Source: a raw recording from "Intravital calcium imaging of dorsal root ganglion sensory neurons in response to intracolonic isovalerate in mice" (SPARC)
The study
The authors image sensory neurons in the intact, surgically exposed L6 dorsal root ganglion of isoflurane-anaesthetised NaV1.8-GCaMP6s mice of both sexes. Isovalerate (200 μM) is given into the colon through a rectal catheter, with or without the 5-HT3 receptor antagonist alosetron 10 minutes earlier, to test for an effect on the neurons and a role of serotonin signalling.

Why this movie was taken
It is one of many recordings made to compare treatments and sexes; this is a male in the alosetron plus isovalerate group. Single-panel confocal movie; grey is GCaMP6s in NaV1.8 neurons, brighter when calcium rises. 447 frames, 0 to about 906 s, so about 2 s per frame (the dataset text says 1 frame per second). 1.66 µm per pixel, field about 850 µm wide. Lightly smoothed, gamma 0.7, one contrast for the whole movie, so brightness cannot be compared between movies. Movement is not corrected. The enema time and the protocol step this file covers are not recorded; it was not selected for its content and may be uneventful.

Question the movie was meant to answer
Does the activity of L6 sensory neurons change during the recording in an animal of the alosetron plus isovalerate group, and if so in which cells and when?

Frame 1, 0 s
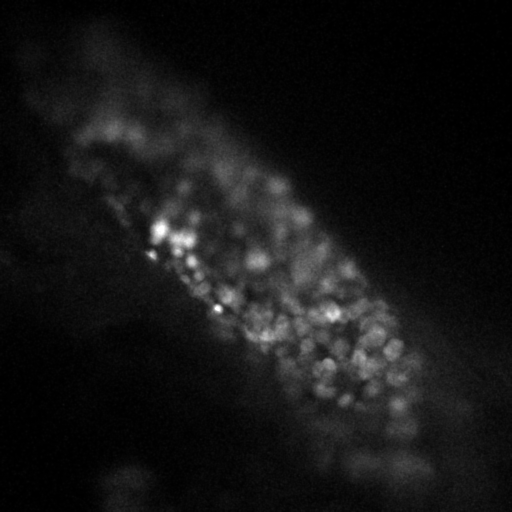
The L6 dorsal root ganglion holds the cell bodies of sensory neurons whose axons run out to the body, including the distal colon, and inward to the spinal cord. NaV1.8 marks mainly small and medium neurons, many of them nociceptors. When such a neuron fires, the spike can invade its soma and open voltage-gated calcium channels, so GCaMP6s brightens within a second or so and fades over seconds; single spikes may be missed. In the gut, isovalerate, a bacterial branched-chain fatty acid, is known to stimulate enterochromaffin cells, whose serotonin excites afferent endings through 5-HT3 receptors. Alosetron blocks that step, so if the pathway dominates, few colon neurons should respond. Only a minority of L6 neurons supply the colon.

At this first time point, packed round somata, roughly 20–30 µm across, are resolved at one end of the ganglion, while those toward the other end are blurred, probably because they lie out of focus on its curved surface. Most neurons show dim to moderate GCaMP6s signal, and a few along one margin are much brighter. Those could be firing, carrying high resting calcium after surgical stress, or simply expressing more sensor; one frame cannot separate these, so this is the baseline.

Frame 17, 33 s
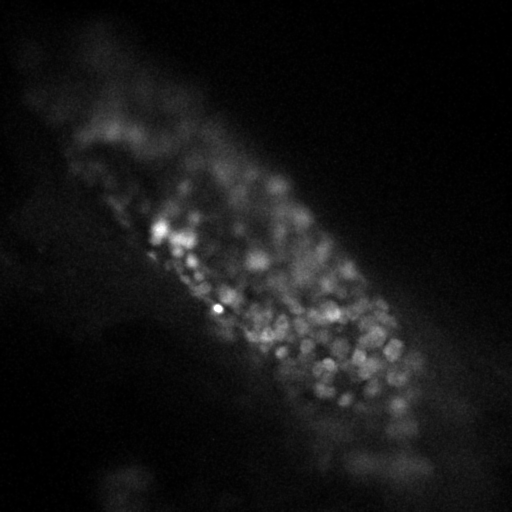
A few individual neurons are firing against a quiet ganglion. One small soma at the edge of the well-resolved end, barely visible through 22 s, is bright by 26 s and partly faded at 33 s; this fast rise and slower decay fits a short burst of spikes, with calcium entering and then being pumped out or buffered. A second neuron about 100 µm away, among the packed somata, was bright at 0 s, sank by 16–22 s, brightened again by 24 s and is fading now, so it probably fires repeatedly. Their near-coincidence could be shared input or chance.

Along the bright margin, the small outermost cell loses most of its signal over the interval, as if recovering from earlier activity. Another small cell, already intense at 0 s, climbs to the display ceiling within about 12 s and stays there, suggesting sustained calcium. The large bright neurons there hold steady, favouring high resting calcium or sensor level over bursts. Neighbouring cells stay unchanged, which argues against a focus shift. Without the enema time, this could be ongoing spontaneous firing.

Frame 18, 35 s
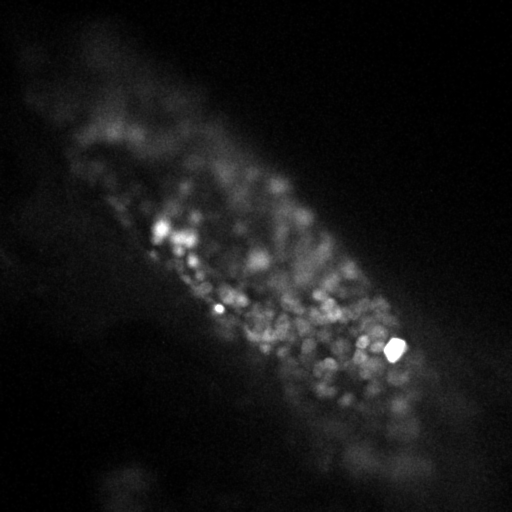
A scattered group of neurons fires together. The strongest response is in a neuron at the edge of the well-resolved end. Its soma was only moderately bright at 33 s, yet within a single 2 s interval GCaMP6s fills the whole cell to saturation. A jump this fast and large fits a high-frequency burst, with many spikes opening voltage-gated calcium channels. At roughly 35 µm across, the cell is among the larger labelled neurons here. Saturation hides its true peak, and its target organ is unknown.

In the same 2 s at least seven smaller somata also brighten, several of them strongly: two beside the saturated cell, two deeper in the pack and one just inside the bright margin, over 200 µm away. Cells between them stay unchanged, so this looks like selective recruitment rather than a change of focus. The ganglion also slips sideways by about 1 µm at this moment, far too little to move 20 µm somata in or out of view, though it leaves some small or blurred changes doubtful. A brief body movement that both shifts the tissue and excites mechanically sensitive endings would explain the timing, but that is a guess. The small soma that flashed at 26 s is still fading, and the small intense margin cell stays high.

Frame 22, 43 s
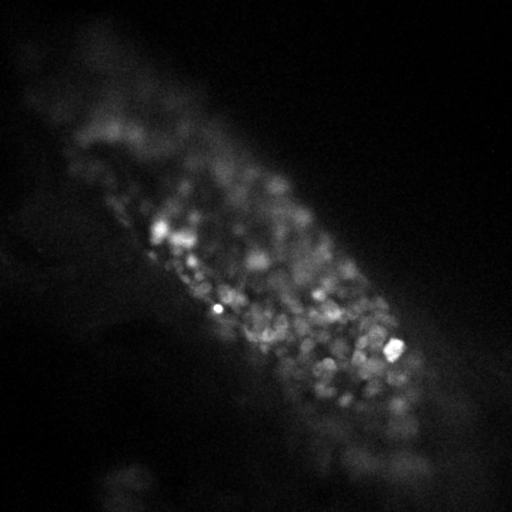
The neurons that fired together are now clearing their calcium. In the large edge neuron GCaMP6s stays at the display ceiling from 35 to 41 s and begins to fall by 43 s, when uneven signal within the soma becomes visible again. Bright for at least 6 s, this cell either kept firing after the first burst or took up a calcium load that pumps, exchangers and probably mitochondria need seconds to remove. Saturation hides which, and when the decline really began.

The smaller responders show more. They peak at 37 s, sag at 39 s, and at 41 s two of them rise clearly again: one deep in the pack about 150 µm from the large neuron, and one close to it. A third, just beside the large neuron, shows only a slight second bump. Two volleys about 4 s apart, shared by separated cells, point to a common drive that came in at least two pulses. All then decline over seconds, as expected for GCaMP6s after a burst. The small margin cell remains high, while a small soma beside the large bright margin neurons, bright until now, loses much of its signal. The response is shared but limited to a minority of neurons; most of the ganglion does not join.

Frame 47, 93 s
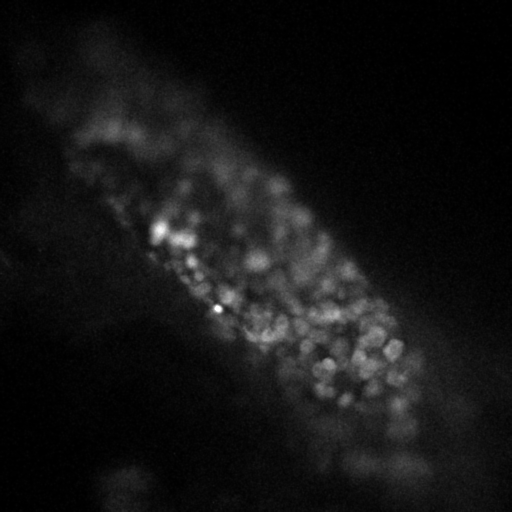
The large edge neuron clears most of its calcium quickly. Its soma, near the display ceiling at 43 s, is only moderately bright by 51 s and back near its starting level by about 60 s. It then stays quiet apart from a small, brief rise at 89 s, so one strong discharge followed by extrusion and buffering fits better than continued firing. By 93 s its darker centre, probably the nucleus, shows within a brighter rim.

Two of the small neurons that fired with it are active again together. The deep packed cell and the one near the large neuron both rise between 75 and 77 s; the first is nearly clear by 87 s, the second peaks at 79 s and fades more slowly. Their repeated pairing, with neighbours steady, makes shared input likelier than chance. The small edge soma that flashed at 26 s flashes again at 67–69 s, about 40 s later and without them, and the packed neuron that was bright at 0 s keeps cycling up and down, so these two follow their own timing.

The small margin cell stays high. Shared and independent activity therefore coexist in a small number of neurons.

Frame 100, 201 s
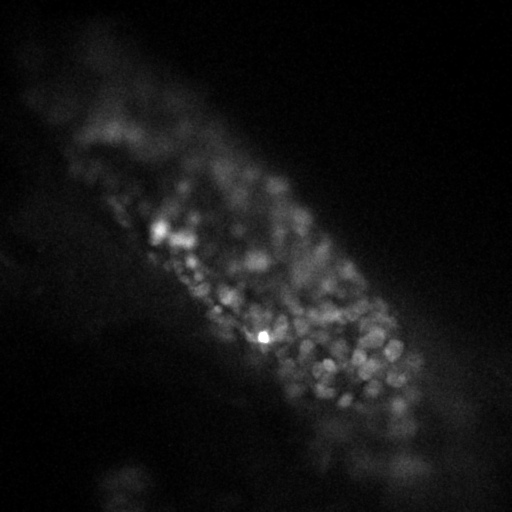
The group that fired together at 35 s is recruited again. At 97–100 s the deep packed neuron, one near the large edge neuron and the one just inside the bright margin all flare, with weaker rises in others, but this time without the large neuron. Smaller combinations follow near 115, 124 and 160 s, with membership changing each time. Shared but variable drive fits this better than independent firing, and no tissue displacement accompanies these later events. The large neuron fires only briefly, near 140 and 162 s.

A small neuron on the ganglion's margin, about 20 µm across, enters a prolonged high-calcium state. It jumps to its plateau within a few seconds at 162–167 s and stays there without a break to 201 s. The large neuron cleared a strong burst within about 15 s, so sustained or repeated firing is more likely here, though failing clearance in a stressed cell is possible. The small intense margin cell, about 80 µm away, does the opposite: it fades from about 95 s and is low by 160 s, so its elevation was a reversible calcium rise.

The packed neuron bursts about every 25–30 s, and the small edge soma about every 40 s (near 102, 142 and 187 s). Such regular timing suggests intrinsic pacing or a rhythmic input. Most neurons hold steady, and nothing here can be tied to isovalerate without the enema time.

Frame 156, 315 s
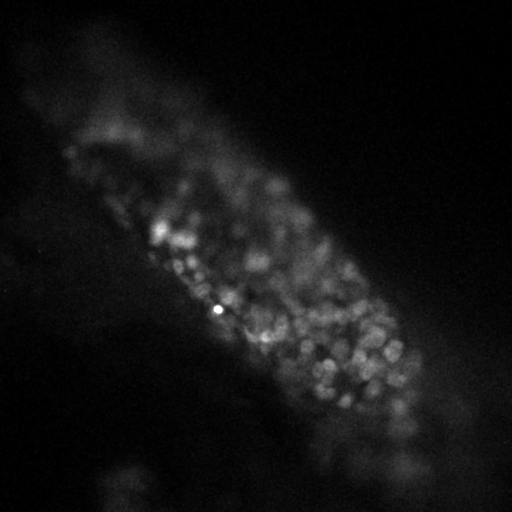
The two small margin neurons trade states again, so their prolonged high calcium is reversible and, in at least one of them, recurrent. The neuron at the display ceiling at 201 s is still there at 219 s, then falls slowly from about 230 s and is still a little above its cluster at 315 s. This recovery weakens the idea of failing calcium clearance; the slow fall probably reflects firing that tapers off. The margin neuron about 80 µm away, the one that had faded by 160 s, climbs in steps at 234 and 254 s, jumps to saturation at 266–268 s and stays there to 315 s. Stepwise entry suggests separate bursts that finally merge into sustained firing. The alternation could be chance: DRG somata lack conventional synapses with one another, and coupling through satellite glia would be a guess here.

The packed neuron keeps its rhythm, with bursts at about 219, 246, 274 and 294 s, and the small edge soma bursts near 234 and 270 s, each on its own schedule. A small soma in the cluster beside the bright margin neurons fires once, at about 309 s, and clears within about 12 s. A small soma at the far, blurred end steps up at 232 s and stays modestly raised. The group that fired together earlier is silent, and most neurons hold steady.

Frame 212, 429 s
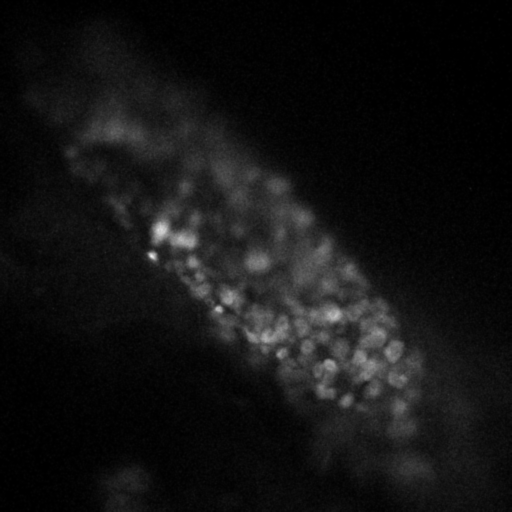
Prolonged high calcium is still moving between small neurons on the ganglion's margin. The neuron saturated at 315 s stays near the display ceiling through about 374 s, then falls to 429 s, remaining above its neighbours. Its saturated state therefore lasts more than 100 s before tapering, probably as firing slows. The neuron that was saturated at 201 s finishes its recovery, apart from one small, brief rise at 380 s. A third small soma, the outermost cell that faded early in the movie, begins to rise at about 349 s and is bright from 366 to 429 s. Its rise precedes the other's decline, so the two overlap and strict alternation looks less likely.

The packed neuron and the small edge soma go on bursting rhythmically, the first near 323, 351, 372, 400 and 429 s, the second near 323, 374 and 422 s. Their bursts coincide at times only because one cycle is about 28 s and the other about 46 s, so shared input is not needed.

At about 420 s several members of the group that fired together earlier, including the deep packed neuron and the one just inside the margin, brighten weakly and briefly in the same few seconds. The shared drive has therefore returned after some 260 s of silence, but feebly. Most other neurons stay steady, and none of this can be assigned to isovalerate.

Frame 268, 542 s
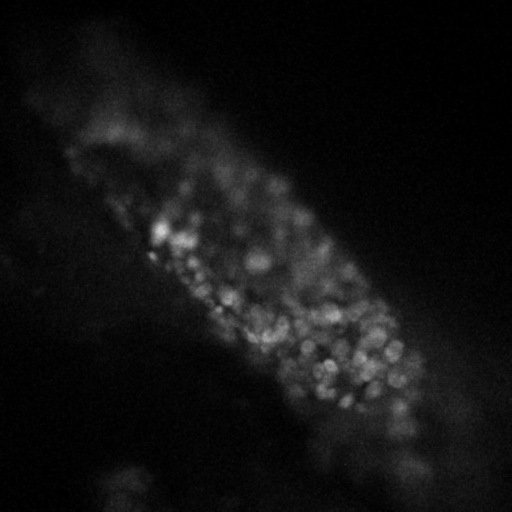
One long calcium elevation on the ganglion's margin gives way to another. The margin neuron that was tapering at 429 s brightens again at 441–447 s, then is much dimmer by 467 s and stays low. Its decline was therefore interrupted by renewed calcium entry, probably another burst, rather than being a smooth recovery. The outermost neuron stays bright past 467 s, then fades to a modest level by 524–542 s, as if its firing slowed. Meanwhile a small soma tucked beside the large bright margin neurons, about 45 µm from the outermost cell, rises from its surroundings at 467–473 s, holds a plateau for about a minute and is falling by 540 s. It is the same soma that was bright at the start and dimmed near 40 s, so the long-elevation pattern occurs in at least four small margin neurons and recurs in this one too.

The small edge soma flares at 467 and 504 s and clears its calcium within about 20 s each time. The packed neuron bursts near 451, 479, 508 and 538 s, sometimes close to the edge soma and sometimes not. The two keep separate rhythms, so no shared input is needed. Most other neurons hold steady, with no sign of recruitment across the ganglion.

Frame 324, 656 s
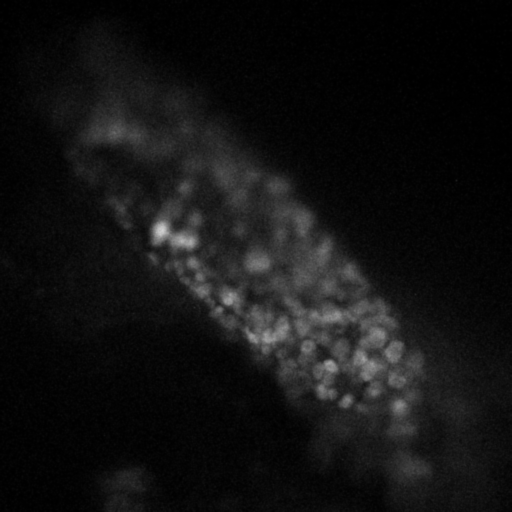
The margin neurons return to low calcium, leaving rhythmic bursts in a few cells. The outermost one, modestly bright at 542 s, is close to its surroundings by 656 s, and the small soma beside the large bright neurons loses most of its extra signal within about 15 s of 542 s. Their long elevations have therefore reversed too, probably because firing stopped and pumps and exchangers caught up.

The small edge soma bursts at about 554, 597 and 642 s, each time clearing within about 20 s. The packed neuron bursts near 569, 597, 619 and 648 s. The two coincide at 597 s but not elsewhere in the interval, as expected when two independent cycles of different length drift past each other. Whether each rhythm is set by the neuron's own membrane or by a cyclic stimulus in its target organ cannot be told from the soma.

The large edge neuron that discharged at 35 s brightens slightly and briefly at 617 s, perhaps a weak discharge. The group that fired with it stays silent, and most cells hold steady, so there is still no sign of ganglion-wide recruitment.

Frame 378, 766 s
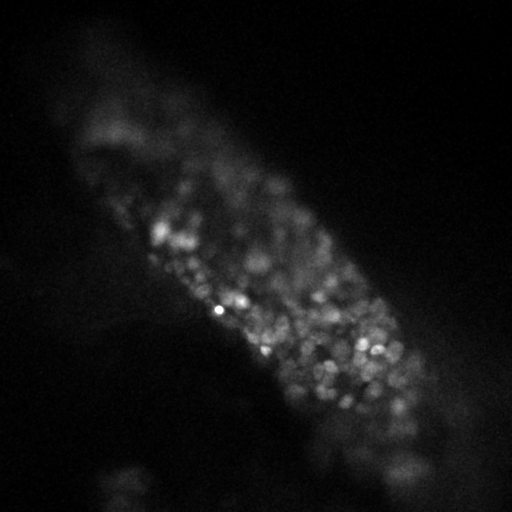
Several neurons fire together again. At 766 s, two adjacent packed somata, one small margin soma and another just inside the margin are clearly brighter than at 764 s, with weaker rises in a few deeper cells. Most of these are the cells that fired together at 35 and 97–100 s, and after hundreds of seconds of near silence their recruitment as a set argues for a shared drive rather than chance overlap. The strongest responders span about 240 µm while many neighbours hold steady, and no tissue displacement like that at 35 s accompanies this event, so a focus or movement artefact is unlikely. A stimulus common to their endings, such as gut distension or a muscle contraction, is plausible but unproven. The large edge neuron does not join; it fired on its own, briefly, at 721 s. The small margin soma gave a separate burst about 6 s before the others.

Before this, a small margin neuron began another prolonged calcium elevation. It stirs from about 664 s, jumps to saturation at 684–686 s, sags to a minimum at 723–729 s, then is saturated again from about 740 through 766 s. The dip suggests repeated firing rather than one slow clearance, and it shows that the margin's quiet at 656 s was only a pause. Neither event can be assigned to isovalerate without the enema time.

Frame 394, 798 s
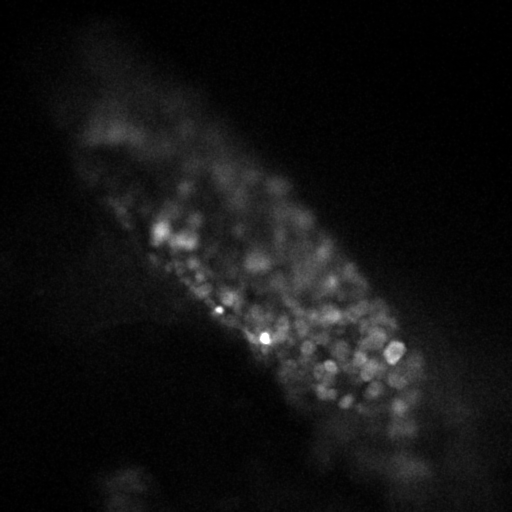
The neurons that fired together at 766 s clear their calcium over the next 8–10 s: still bright at 768 s, they are partly faded at 772 s and near baseline by 776–778 s. This smooth decline is what GCaMP6s shows after a short burst, which supports genuine shared firing rather than a momentary movement.

After about 15 s with little change in the group, single cells fire again. The packed neuron gives its next rhythmic burst at 792 s and is fading by 798 s. From 794 s two somata about 220 µm apart flare while most neighbours hold steady. One is the small margin neuron that was high around 200 s; it climbs from baseline almost to its plateau in about 4 s, as it did then. The other is the large edge neuron that discharged at 35 s, so far only modestly brighter. A small deep neuron from the co-active group also rises by 798 s. These cells can fire repeatedly over minutes, but their coincidence here could be chance.

The other margin neuron stays saturated to about 780 s and then sags steadily to 798 s, much as it did before its dip near 725 s, so this may be a pause in firing rather than recovery.

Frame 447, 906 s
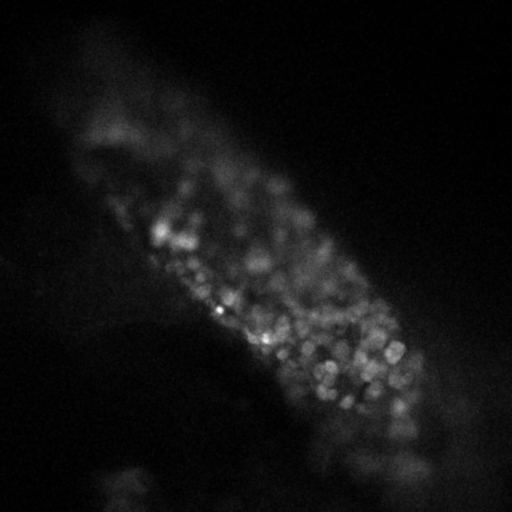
The large edge neuron discharges strongly once more and the co-active group fires with it. At 802 s its soma saturates, and in the same 2–4 s the two deep cells and the two somata beside it flare, with weak rises in others, while most neighbours hold steady. All fall back over about 10 s, and no tissue displacement accompanies them, so the large neuron can join this group without a detectable movement. It adds small bursts near 816 and 823 s and a modest rise at 906 s.

The two prolonged responders on the margin end the recording lower. The one that rose just before 798 s holds its plateau to about 840 s, then tapers with a brief rebound near 865 s and is still somewhat above its cluster at 906 s. The other dips at 802 s, refires to saturation by about 812 s, dips again near 883 s, recovers, and is falling at 906 s. Its dips come about 80 s apart, so its long elevation looks like firing that pauses and restarts.

The packed neuron keeps bursting near 821, 849 and 886 s, and the small edge soma near 806, 857 and 902 s. The large bright margin neurons have dimmed slowly since the start, through bleaching, falling calcium or slow focus drift.

Over the whole movie, activity changes in a few repeatedly active cells and one co-active group, with no lasting population response. That would fit 5-HT3 block, but equally spontaneous firing or no colonic stimulus; without the enema time or a control, this movie cannot decide.

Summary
NaV1.8 sensory neurons in the L6 ganglion carry signals from body tissues to the spinal cord. Firing can open calcium channels in the soma, so GCaMP6s brightens, then dims as calcium is removed. Here a minority of neurons changed strongly while most held steady, in three patterns. A scattered group fired together: at 35–41 s with a large edge neuron, at 97–100 s without it, in smaller combinations to 160 s, weakly at 420 s, then strongly at 766 s, and at 802 s with the large neuron again saturated. Each strong event decayed over about 10–20 s. Two single cells burst rhythmically throughout: a packed neuron about every 28 s and a small edge soma about every 46 s, independently of each other. Small margin neurons instead stayed high for tens of seconds to minutes. One was high from 0 to about 110 s, 266 to about 400 s with a brief return at 443 s, and from 684 s to the end with dips. Another was high from about 165 to 240 s and from 796 s, tapering after 840 s. The outermost was bright from about 360 to 510 s, and a fourth from 470 to 540 s. Repeated firing probably drove the long elevations, but spikes were not recorded.

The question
The movie answers this partly. Activity does change, and in identifiable cells. The co-active group was active from 35 to 160 s, almost silent until 766 s except for a weak event at 420 s, and active again at 766 and 802 s. The margin neurons switched state over minutes, and the rhythmic cells hardly changed. I saw no lasting population response. The movie cannot show whether isovalerate acted, or alosetron blocked it: the enema time is unknown, activity was present from the start, and no colonic neurons were identified; these are under 10% of L6 neurons in mouse [PMC6513768]. Some firing is expected without a stimulus: about 4% of DRG neurons were spontaneously active in anaesthetised mice in other work [PMC6625980]. Another recording of this study, with isovalerate but no alosetron, also contains rhythmic and long-elevation cells, so these patterns alone do not mark the treatment.

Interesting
1. The same scattered neurons fired together at 35, 98, 766 and 802 s, with changing membership. This is far from chance overlap, and only the first event came with a tissue displacement (about 1 µm). A common peripheral stimulus, such as a gut or bladder contraction or a body movement, is my favoured guess. Coupled firing within the ganglion is an alternative, although in other work clustered firing of adjacent neurons was seen after nerve injury and not in sham controls [PMC12140901]. Colonic and bladder pressure recording, muscle recording and retrograde labelling would test it.

2. One small margin neuron had three long calcium episodes, separated by minutes of low signal, the last broken by dips about 80 s apart (723, 802 and 883 s). This could be slow intrinsic bursting, recurring input, or injury discharge at an exposed surface. I am confident of the recurrence, not the cause. Patch recording, or blocking the dorsal root and peripheral nerve separately, would locate the source.

3. A packed neuron and a small edge soma burst with steady but different periods for 15 minutes. Intrinsic pacing or cyclic input from a target organ could do this. Blocking the peripheral nerve would separate them: an intrinsic rhythm should survive.

